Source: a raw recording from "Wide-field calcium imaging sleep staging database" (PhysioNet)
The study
A collection of GCaMP recordings of the dorsal cortex of 12 mice at 16.81 Hz, in 10 s epochs scored by the authors as wake, NREM, REM or artefact. As the name says, it is a sleep-staging database.

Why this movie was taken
It is one of many recordings, and was not chosen for what it shows; this minute of mouse Ms10 was picked to hold a change of state if there was one. The authors' scores for successive 10 s epochs are awake, NREM, NREM, awake, awake, awake. No stimulus or treatment is stated, nor the exact genotype. Single view of the whole dorsal cortex, front apparently up. Grey level is the processed GCaMP calcium signal: mid-grey baseline, white +3.2%, black -3.2%; outside the brain is also black. One contrast is used throughout. 504 frames cover 0 to 60 s (about 0.12 s apart), each the mean of 2 and enlarged 4-fold. Scale not recorded. Single cells are not resolved. The whole-brain mean appears to have been removed, so shared slow waves are hidden and regions can look opposed.
Question the movie can be used to ask: how does the pattern of calcium signal across the dorsal cortex vary over this minute, and does it differ between epochs scored awake and NREM?

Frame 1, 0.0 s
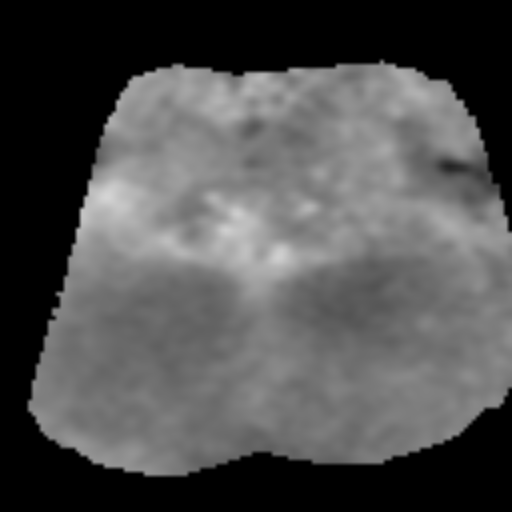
The dorsal cortex of mouse Ms10 is being filmed whole: both hemispheres meet at the midline, with frontal and motor areas apparently in front, somatosensory areas behind and to the sides, and retrosplenial and visual areas at the back. GCaMP brightens when calcium enters active neurons, so each pixel reports the pooled activity of many cell bodies, dendrites and axons. From other work, waking cortex tends toward regionally varied activity set by movement, sensation and neuromodulators such as noradrenaline and acetylcholine. In NREM, the falling modulatory tone lets neurons alternate between joint firing and silence, producing slow waves. The recording lets us ask whether regional patterns shift as the scores go from awake to NREM and back. Because the shared mean appears to have been removed, each value is activity relative to the rest of cortex.

In this first epoch, scored awake, medial cortex midway along the midline and a lateral patch of one hemisphere are relatively active, while posterior cortex on both sides sits slightly below baseline. That front-to-back division is roughly bilateral, as callosal and common thalamic inputs would favour. The narrow, very dark streak in the opposite lateral cortex is probably vascular rather than neuronal silence, since absorbing blood could produce it.

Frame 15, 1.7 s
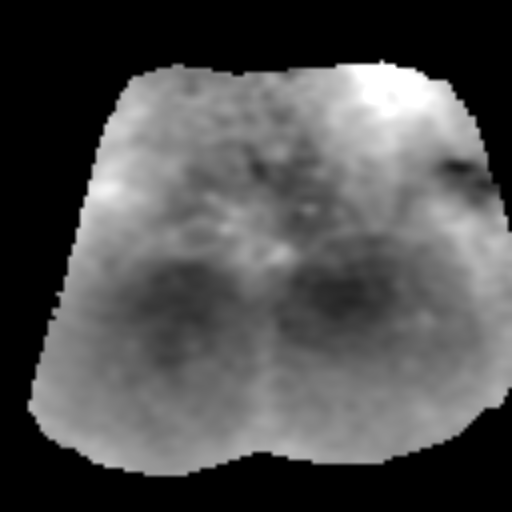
Anterolateral frontal cortex becomes strongly active in one hemisphere, the one with the dark streak. Its calcium signal climbs from the start, faster from about 0.6 s, to roughly 2% by 1.5 s, then jumps by nearly another 1% within about 0.12 s at 1.7 s and reaches back toward sensorimotor cortex. The slow climb fits calcium building up in firing neurons. The jump comes with abrupt changes across the whole cortex and at the opposite frontal and lateral margins, so brain displacement probably adds to it. In mice, the face and mouth motor field of anterolateral motor cortex takes part in spontaneous licking (PMC10255067), so a small orofacial movement in this awake epoch is a plausible cause, though behaviour is not shown.

Posteromedial cortex, probably parietal and medial visual areas, falls on both sides from about 0.6 s, before the frontal jump, so mean removal alone does not easily explain its early phase. The sharper dip at 1.7 s, shared by medial sensorimotor cortex, may be partly that subtraction. The lateral streak nearly fades and then returns with the jump, which fits a vessel or edge shifting under the camera, but does not prove it.

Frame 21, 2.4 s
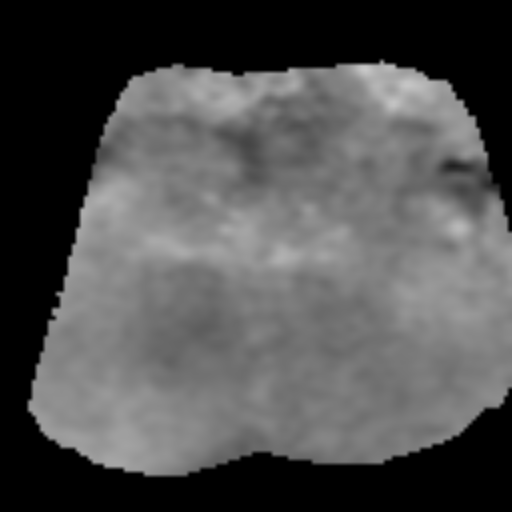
The frontal burst is ending and the cortex is returning to a more even pattern. Anterolateral frontal cortex stays strongly active until about 1.9 s, then fades to a modest rim by 2.4 s. Firing has probably dropped, leaving pumps and exchangers to clear calcium and GCaMP to release it, so spiking may have stopped earlier than the signal suggests.

Posteromedial cortex stays low on both sides until about 1.9 s, then recovers over roughly half a second. Its core on the side of the frontal burst began lower yet recovers more by 2.3 s. Subtracting one shared mean cannot create that difference, so some of the recovery is probably regional. However, the shared signal may instead have been regressed point by point, as the Culver lab has done elsewhere (PMC5648115), which could weight the two sides unequally. Medial and adjacent sensorimotor cortex remain mildly active as a band across both hemispheres.

The lateral streak enlarges within about 0.1 s at 1.8 s and shrinks by 2.1 s. Blood volume usually changes more slowly, so slight brain movement over a vessel now seems likelier, keeping movement a candidate for the whole episode.

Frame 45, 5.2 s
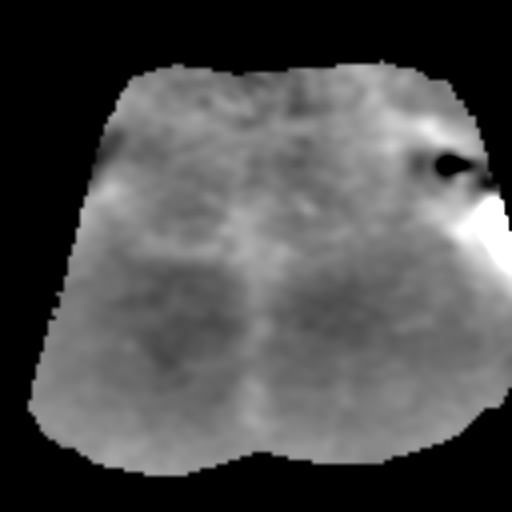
Posteromedial cortex, probably parietal and medial visual areas, turns relatively quiet again, so its earlier recovery was brief. Activity is nearly even at 2.9 s, then falls first in the hemisphere opposite the streak by 3.3 s and in both by 3.8 s. The drop eases around 4.6 s and broadens by 5.2 s. It begins before the lateral margin brightens strongly and largely spares medial sensorimotor cortex, so mean removal alone does not explain it. Shared thalamic and callosal input could couple the two sides, with weaker sensory or arousal drive a possible cause.

A midline band, over retrosplenial cortex and the sagittal sinus, stays near baseline while its neighbours quieten. It flares for only about 0.2 s at 4.8 s, just as the lateral streak swells, then falls back. That brevity and timing fit brain displacement at the sinus better than a lasting retrosplenial response.

At the lateral margin, the streak darkens abruptly at 3.6 s and again at 4.7 s, while adjoining cortex brightens steadily to the top of the range. Brain movement across a vessel or edge probably dominates there, though lateral sensory activity may be mixed in.

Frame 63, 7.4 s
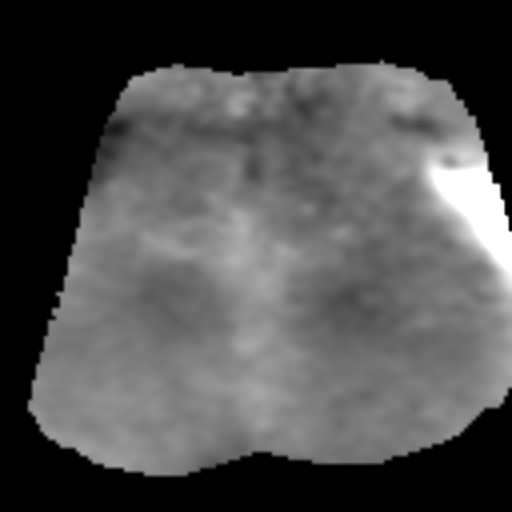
The cortex swings from relatively active in front and quiet behind to nearly the reverse. Posteromedial cortex, probably parietal and medial visual, deepens its quiet phase on both sides until about 6.7 s, while anterolateral frontal cortex on the streak side stays raised. Within about 0.7 s, frontal and motor cortex then falls slightly below baseline and posterior cortex recovers, earliest toward the back and more fully opposite the streak. A parietal core stays low on both sides. One possibility is that a brief movement or arousal bout ended and frontal firing eased, but mean removal can exaggerate such opposition.

The midline band persists and broadens by 7.4 s. A fixed sinus alone explains that spread poorly, so retrosplenial and neighbouring neurons probably contribute.

At the lateral margin the dark streak shrinks to a remnant by 6.3 s as the bright patch expands, then holds for a second. Its abrupt front border still suggests displacement at a vessel or edge, now sustained, though neural activity may be mixed in.

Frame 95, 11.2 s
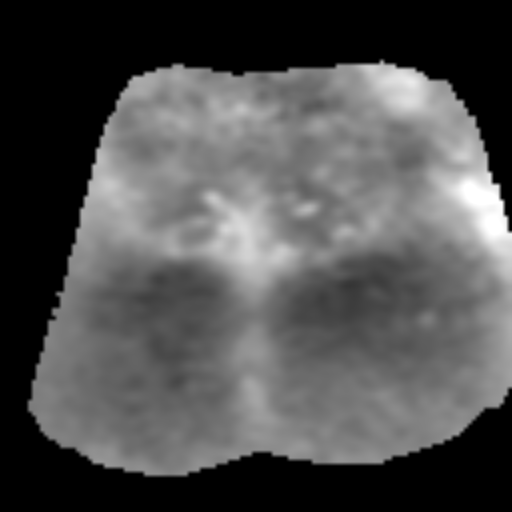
Sensorimotor and parietal cortex separate more sharply shortly before the score changes from awake to NREM at 10 s. Posteromedial cortex, probably parietal and medial visual, falls again on both sides by 8.0 s. At 9.2 s it drops further while sensorimotor cortex rises, and within about 0.12 s the difference between them doubles from 0.7% to 1.3%. A brief movement is plausible, because fine bright branches near the midline sharpen in the same step and the bright lateral patch begins to shrink, so slight brain displacement probably adds to the jump.

The division eases by 10.6 s and returns over a wider area at 11.2 s, with a matching border in both hemispheres, which fits areas sharing thalamic and callosal input. The contrast began while the mouse was scored awake and waxes and wanes, so it does not mark sleep onset; any slow wave common to the whole cortex would be hidden.

The branches are clearest by 11.2 s, while the strip behind them narrows. That vessel-like shape weakens my earlier retrosplenial reading of the broadened midline: blood probably contributes more than I allowed. The lateral patch loses its abrupt front border, perhaps because the brain settles.

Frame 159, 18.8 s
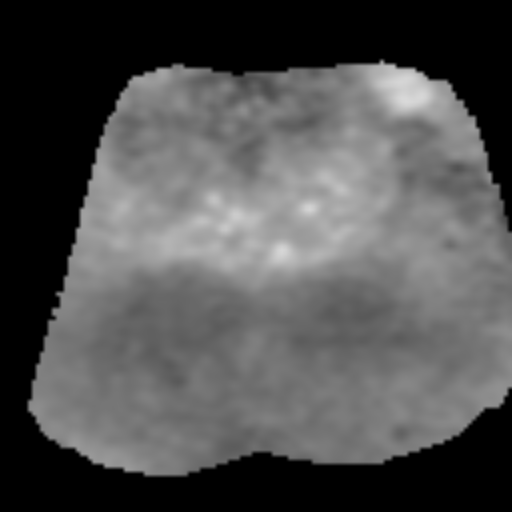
The contrast between active sensorimotor cortex and quieter posteromedial cortex persists through this NREM-scored epoch, but its strength fluctuates. Posteromedial cortex recovers partly by 12.5 to 13.7 s. Within about 0.12 s at 14.7 s it falls on both sides as sensorimotor cortex brightens, with little change at the streak. A twitch or brief arousal could do this, though the vessel-like branches sharpen too, so displacement may contribute. It eases, then falls more smoothly and deeply at 17.5 s, most in the hemisphere opposite the streak, and recovers by 18.8 s. Recurrent drops in synaptic drive could produce this, but similar swings occurred in the awake epoch, so they are not a sleep signature here.

Lateral cortex loses its strong signal over several seconds and ends slightly below baseline. Reduced movement and sensory input would fit, as would slow blood changes or the brain settling. The anterolateral frontal focus stays raised, so movement alone explains it less well than I suggested.

The posterior midline strip fades, returns with the 17.5 s dip and fades again, so it may be sinus tissue that simply does not follow its neighbours. By 18.8 s the branched vessel-like pattern blurs into a patchier bilateral sensorimotor band, perhaps more neuronal.

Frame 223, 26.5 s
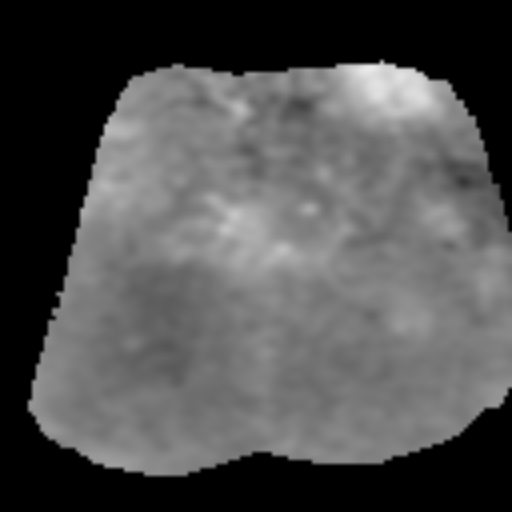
Posteromedial cortex goes through two relatively quiet phases in this NREM-scored stretch, and the hemispheres leave the second unequally. It deepens first on the streak side at 20.2 s, then on both sides by 21.4 s, and is lowest near 22.4 s. It partly recovers by 23.6 s, is low again from about 24.2 to 25.7 s, and at 26.5 s the streak side is near baseline while the other stays low. Local thalamic or cortical drive may differ between hemispheres, though slow blood changes or unequal removal of the shared signal remain possible.

Lateral sensorimotor cortex brightens with each phase, at 22.4 s and again at 25.6 s, more strongly opposite the streak, so linked areas probably rise together. The anterolateral focus peaks near 22.4 s.

The bright spots near the midline keep fixed positions throughout, which weakens my suggestion that the patchiness at 18.8 s was more neuronal. The lateral streak darkens within about 0.12 s at 19.8 s, and again at 25.8 s, just as the second quiet phase starts to lift. So abrupt displacement, probably from twitches or brief arousals, continues under the NREM score, and the second may share a cause with the recovery.

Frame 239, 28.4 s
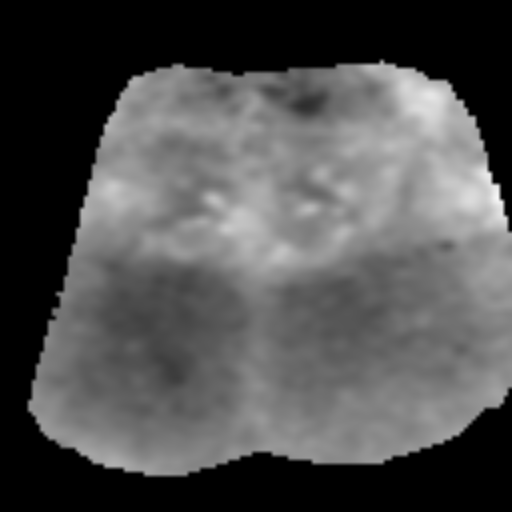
Sensorimotor and posteromedial cortex lose their division almost completely, then rebuild it. At 26.6 s the lateral streak turns black within about 0.12 s, too fast for most blood volume changes. The anterolateral focus jumps and sensorimotor cortex on the streak side dips below baseline at the same moment, and posteromedial cortex on that side rises briefly above baseline by 26.9 s. A twitch or brief arousal within this NREM-scored epoch is plausible, with displacement and mean removal adding to the changes.

The streak is nearly gone by 27.4 s. Posteromedial cortex, probably parietal and medial visual, begins to fall by then opposite the streak, drops on both sides by 28.0 s and further by 28.4 s. Lateral sensorimotor cortex rises on both sides from about 27.8 s, more brightly on the streak side, and the medial frontal spot there darkens. Matching borders in both hemispheres fit linked thalamic and callosal drive, and the division is strong, though no stronger than those at 17.8 and 22.5 s. Sensory feedback could excite sensorimotor neurons after a twitch, but a delay over a second makes this a loose link. A delayed blood response could contribute, as the bright branches near the midline sharpen again.

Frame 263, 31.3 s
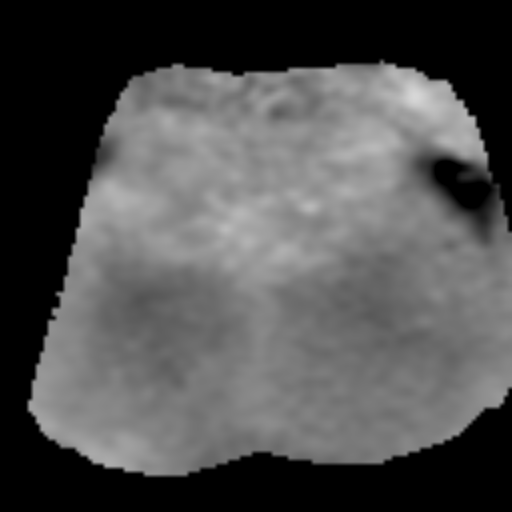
The strong division between sensorimotor and posteromedial cortex relaxes as the score changes from NREM to awake at 30 s. Posteromedial cortex is lowest on both sides near 28.8 s, then recovers, faster on the streak side. At 29.8 s it falls again within a few tenths of a second as both frontal margins brighten briefly, so a small movement or arousal may have occurred just before the score changes. It stays lower opposite the streak until 30.8 s, so local drive probably still differs between hemispheres. Lateral sensorimotor cortex fades from about 29.3 s. Rising arousal could be replacing shared swings with more even firing, but similar relaxations occurred within NREM, and 10 s scoring cannot time the awakening.

At 31.1 s the lateral streak swells to a large black patch within about 0.12 s, and a smaller dark patch appears at the opposite margin. This speed and two-sidedness favour brain displacement, probably from movement, over neuronal silence. The anterolateral focus, which had been fading, brightens by almost 1% in the same instant. It therefore partly follows movement or displacement, even though it is often raised without either.

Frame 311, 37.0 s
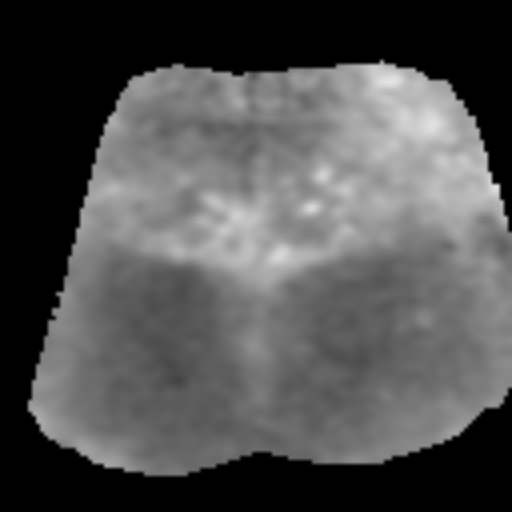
Sensorimotor and posteromedial cortex move apart again soon after the score returns to awake, so I was wrong to suggest that arousal was replacing these swings with more even firing. Posteromedial cortex falls on both sides by 32.2 s, further opposite the streak. Sensorimotor cortex jumps in a bilateral band within about 0.12 s at 33.5 s, one of the most abrupt cortex-wide changes so far, and stays bright until about 34.2 s. The streak reappears and the vessel-like branches sharpen at the same instant, so a movement probably displaced the brain. Displacement explains the jump, while sensory feedback or lingering GCaMP calcium signal may sustain the band. The contrast softens by 35.1 s and partly rebuilds by 37.0 s, with posterior cortex now low more evenly on both sides.

The anterolateral focus is already raised by 32.8 s without a streak, dips at 33.5 s, peaks at 33.8 s, then falls below baseline by about 34.5 s. Local firing may explain the raised phase, but the dip and peak come with displacement. A second shift blackens the streak for a few tenths of a second at 35.2 to 35.3 s, and the focus recovers after it, re-forming more broadly by 37.0 s.

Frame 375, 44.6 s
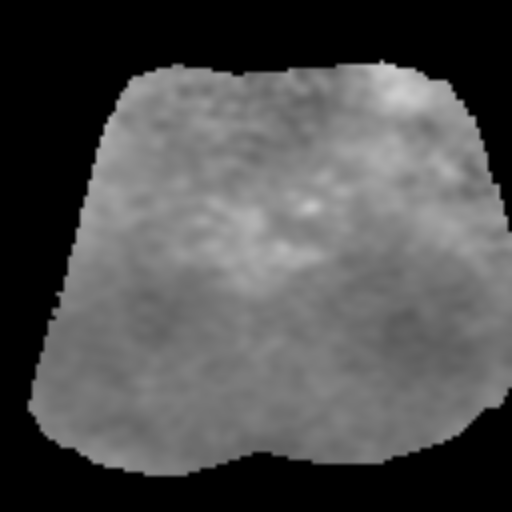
Sensorimotor and posteromedial cortex separate and come together about three times while the mouse is scored awake, so this pattern still does not distinguish waking from NREM. Posteromedial cortex eases by 38.8 s, then falls at about 39.5, 41.8 and 43.4 s, recovering in between, so each cycle takes roughly 2 s. Both hemispheres take part, deeper opposite the streak in the first two and equally in the third. By 44.6 s it has largely recovered, with the clearest remnant in lateral parietal cortex on the streak side. Earlier recoveries lagged on the opposite side, so neither hemisphere always lags, as if local drive varies from cycle to cycle.

The lateral streak stays faint and no abrupt shift occurs, so large brain displacement is not needed for these swings; fluctuating arousal or thalamic drive is more plausible. The anterolateral focus strengthens around each fall and weakens between them, perhaps through shared modulation. However, the vessel-like branches near the midline also fade and sharpen during the cycles, so blood remains a possible contributor.

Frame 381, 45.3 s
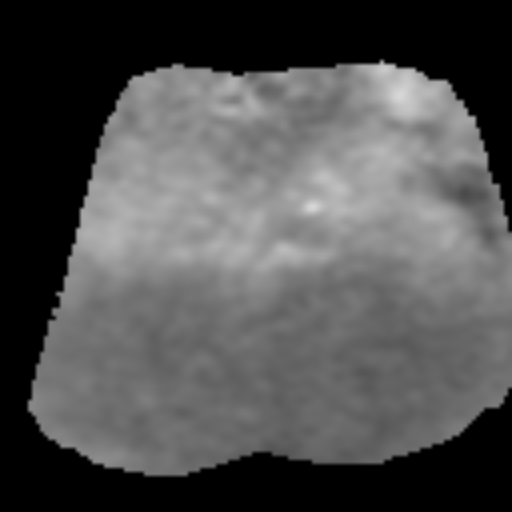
Sensorimotor cortex becomes relatively active on both sides within about 0.3 s, probably as a twitch or other brief movement sends sensory feedback and motor-related signals into it. The lateral streak appears by 44.7 s, reaches black at 44.9 s and is mostly gone by 45.3 s, a speed that again favours brain displacement. Sensorimotor cortex brightens as the streak appears, most clearly toward the lateral side of the opposite hemisphere, and stays raised as it fades, so displacement alone explains the rise poorly. A delayed blood response would also usually be slower.

Visual areas fall on both sides, more on the streak side, where parietal cortex also falls, while opposite parietal cortex barely changes. The result is a nearly even quiet that extends across the midline. Mean removal could deepen this drop as sensorimotor cortex rises, so true inhibition is not established. The anterolateral focus barely changes, although it jumped with the displacement at 31.1 s, so it does not follow every movement. The last swings needed no large displacement, but this one probably involves movement, so similar divisions may have different triggers.

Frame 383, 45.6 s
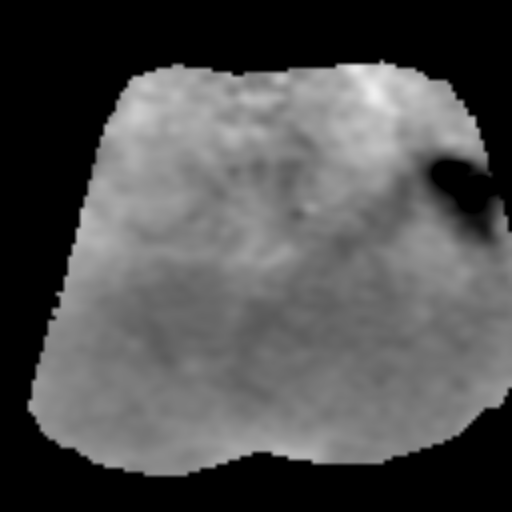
A second, larger movement probably begins here, before sensorimotor cortex has settled from the first. Little changes up to 45.4 s, then within about 0.1 s the lateral streak swells into a large black patch, too fast for most blood volume changes and far deeper than its surroundings, so brain displacement best explains it. The bright spot near the midline fades and gains a dark neighbour, as expected if a fixed vessel shifts slightly.

Frontal cortex becomes relatively brighter on both sides, while sensorimotor cortex on the streak side loses signal along a band running from the patch toward the midline. Motor drive could raise frontal firing, but displacement probably contributes to both changes. Visual areas move back toward baseline, most at the rear edge, while parietal cortex stays low; mean removal may lift them as the patch darkens. The anterolateral focus narrows into a bright streak as the brain shifts, so displacement contributes to it this time.

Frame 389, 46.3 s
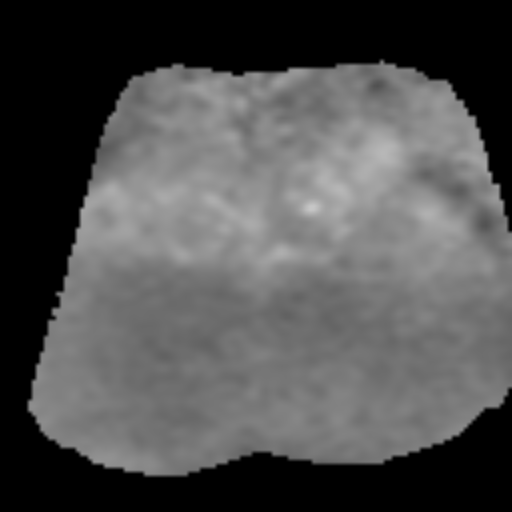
The second movement probably ends here, and sensorimotor cortex stays relatively active on both sides as the brain settles. The lateral streak remains a large black patch until 45.8 s, then shrinks to a faint remnant by 46.3 s. Sensorimotor cortex keeps its bilateral band throughout, so sensory feedback or lingering GCaMP calcium signal probably contributes, although its fixed sharp rear border leaves blood and optics possible.

By 45.7 s, the dark band on the streak side has vanished, and the anterolateral focus and the bright rear edge of visual cortex have largely faded. Pooled GCaMP usually decays more slowly, so those brief changes were mostly displacement, and motor drive is a weaker explanation for the frontal brightening than I suggested.

Frontal cortex then dims more gradually, falling slightly below baseline medially and at the opposite margin by 46.3 s, which could reflect easing motor activity. Parietal cortex stays low on both sides, and the quiet spreads more evenly toward visual areas, so the division outlasts the displacement.

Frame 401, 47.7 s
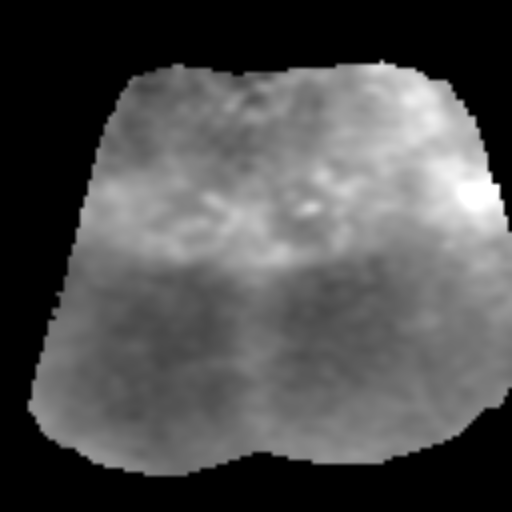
Lateral cortex on the streak side brightens strongly as the movement-related displacement fades. This may be sensory cortex for the face or mouth driven by continuing orofacial movement, but the cause is uncertain. The dark remnant dissolves by 46.8 s, a bright rim appears there, and it spreads inward to reach the top of the range by 47.5 s. A climb over about 0.7 s, with soft borders, could be accumulating GCaMP signal. However, the same place also turned from dark to bright after the displacements at 4.7, 26.6 and 35.2 s, so a stereotyped rebound of the vessel or brain edge, or a delayed blood change, is at least as likely.

Anterolateral frontal cortex on that side dips slightly below baseline near 46.7 s, as it did after the displacement at 33.5 s, then rises from about 47.2 s, while opposite frontal cortex stays low.

Posteromedial cortex falls first opposite the streak, by 46.5 s and before the lateral surge, then on both sides by 47.5 s. Mean removal could deepen the later phase but not easily start it. The midline strip stays near baseline between the two quiet areas, again compatible with sinus tissue.

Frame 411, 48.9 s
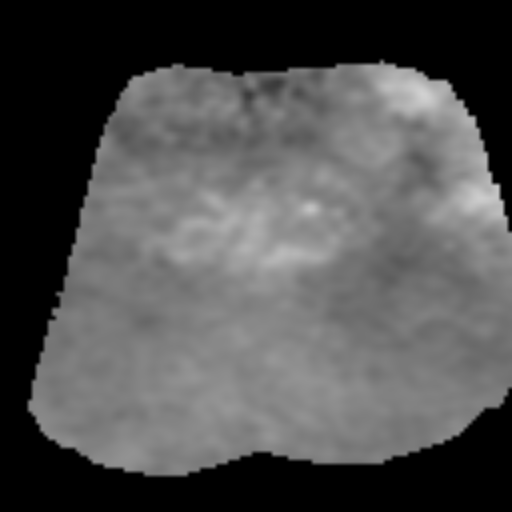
Lateral cortex on the streak side winds down and the front-to-back division relaxes, probably because the changes that followed the movements are ending. The lateral signal leaves the top of the range by 48.1 s and fades smoothly to a modest remnant by 48.9 s, without the streak returning. That gradual decline could be GCaMP signal decaying after firing drops, though the brain settling or a delayed blood change could also fit.

Medial parietal cortex recovers together on both sides, half-way by 48.3 s and close to baseline by 48.8 s. A more lateral parietal patch on the streak side stays low, near -0.4%. The hemispheres therefore differ in which part recovers rather than in overall timing, through local drive, blood or unequal removal of the shared signal. Lateral sensorimotor cortex dims, leaving the medial, vessel-like pattern.

From 48.5 s, a small dark area develops between the lateral remnant and the anterolateral focus, where activity may be falling faster, although a vessel could contribute. Medial frontal cortex stays below baseline, so recovery is incomplete.

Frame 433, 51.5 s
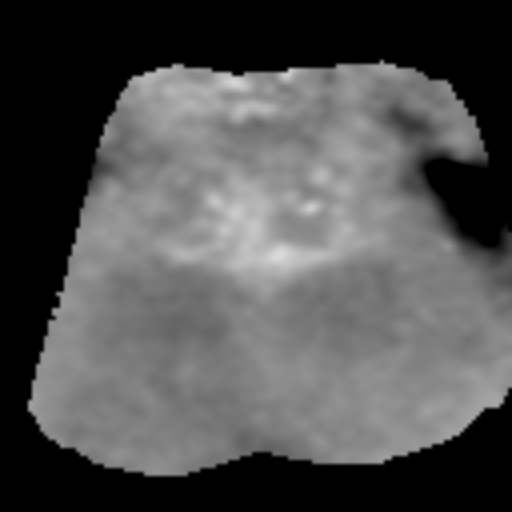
Sensorimotor cortex becomes modestly active again before another probable movement. The division first eases to a nearly even pattern at 50.2 s, then rebuilds by 50.7 s. By 51.1 s lateral sensorimotor cortex opposite the streak has brightened and posteromedial cortex has fallen on both sides, with only faint darkening at the streak. The large black patch opens within about 0.12 s at 51.3 s, so displacement cannot easily explain that earlier change. Motor preparation or an arousal rise could, but the lead is no larger than ordinary swings this minute, so coincidence is equally possible. Medial sensorimotor cortex, and the streak side, rise mainly after the patch opens, when movement, feedback or displacement could act.

Anterolateral frontal cortex is strong until about 50.2 s, fades by 51.1 s, then drops below baseline as the patch opens. At 51.5 s medial frontal speckles abruptly turn from dark to bright and the opposite margin darkens slightly, again favouring brain shift, although motor firing may contribute. Visual areas move back toward baseline, perhaps partly through mean removal.

The small dark area noted at 48.9 s persists beside the site where the patch opens, so a vessel now seems likelier there than falling activity.

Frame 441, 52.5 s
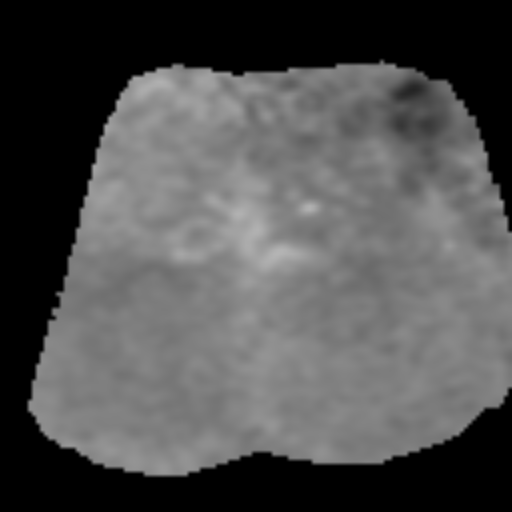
The probable movement ends, and sensorimotor and posteromedial cortex relax toward an even pattern. The lateral black patch holds until 51.7 s, breaks up by 51.9 s and is almost gone by 52.4 s, as expected if the brain settles back. Sensorimotor cortex stays raised until 51.7 s, then dims over the next 0.8 s to a modest medial remnant, while posteromedial cortex recovers on both sides. This gradual fade could be GCaMP signal decaying as sensory feedback and motor drive ease, unlike the second movement, after which the band persisted.

Anterolateral frontal cortex on the streak side instead falls to about -1.1% near 52.1 s, spreading forward from the small dark area, and remains low after the patch goes. It also sank about a second after the displacements at 33.5 and 45.6 s, so this dip seems to belong to the aftermath of movement: reduced firing, slower blood inflow or incomplete settling could each produce it. A fixed vessel, which I favoured at 51.5 s, explains the spread poorly. Medial frontal cortex loses its bright speckles by 51.7 s, supporting displacement for those.

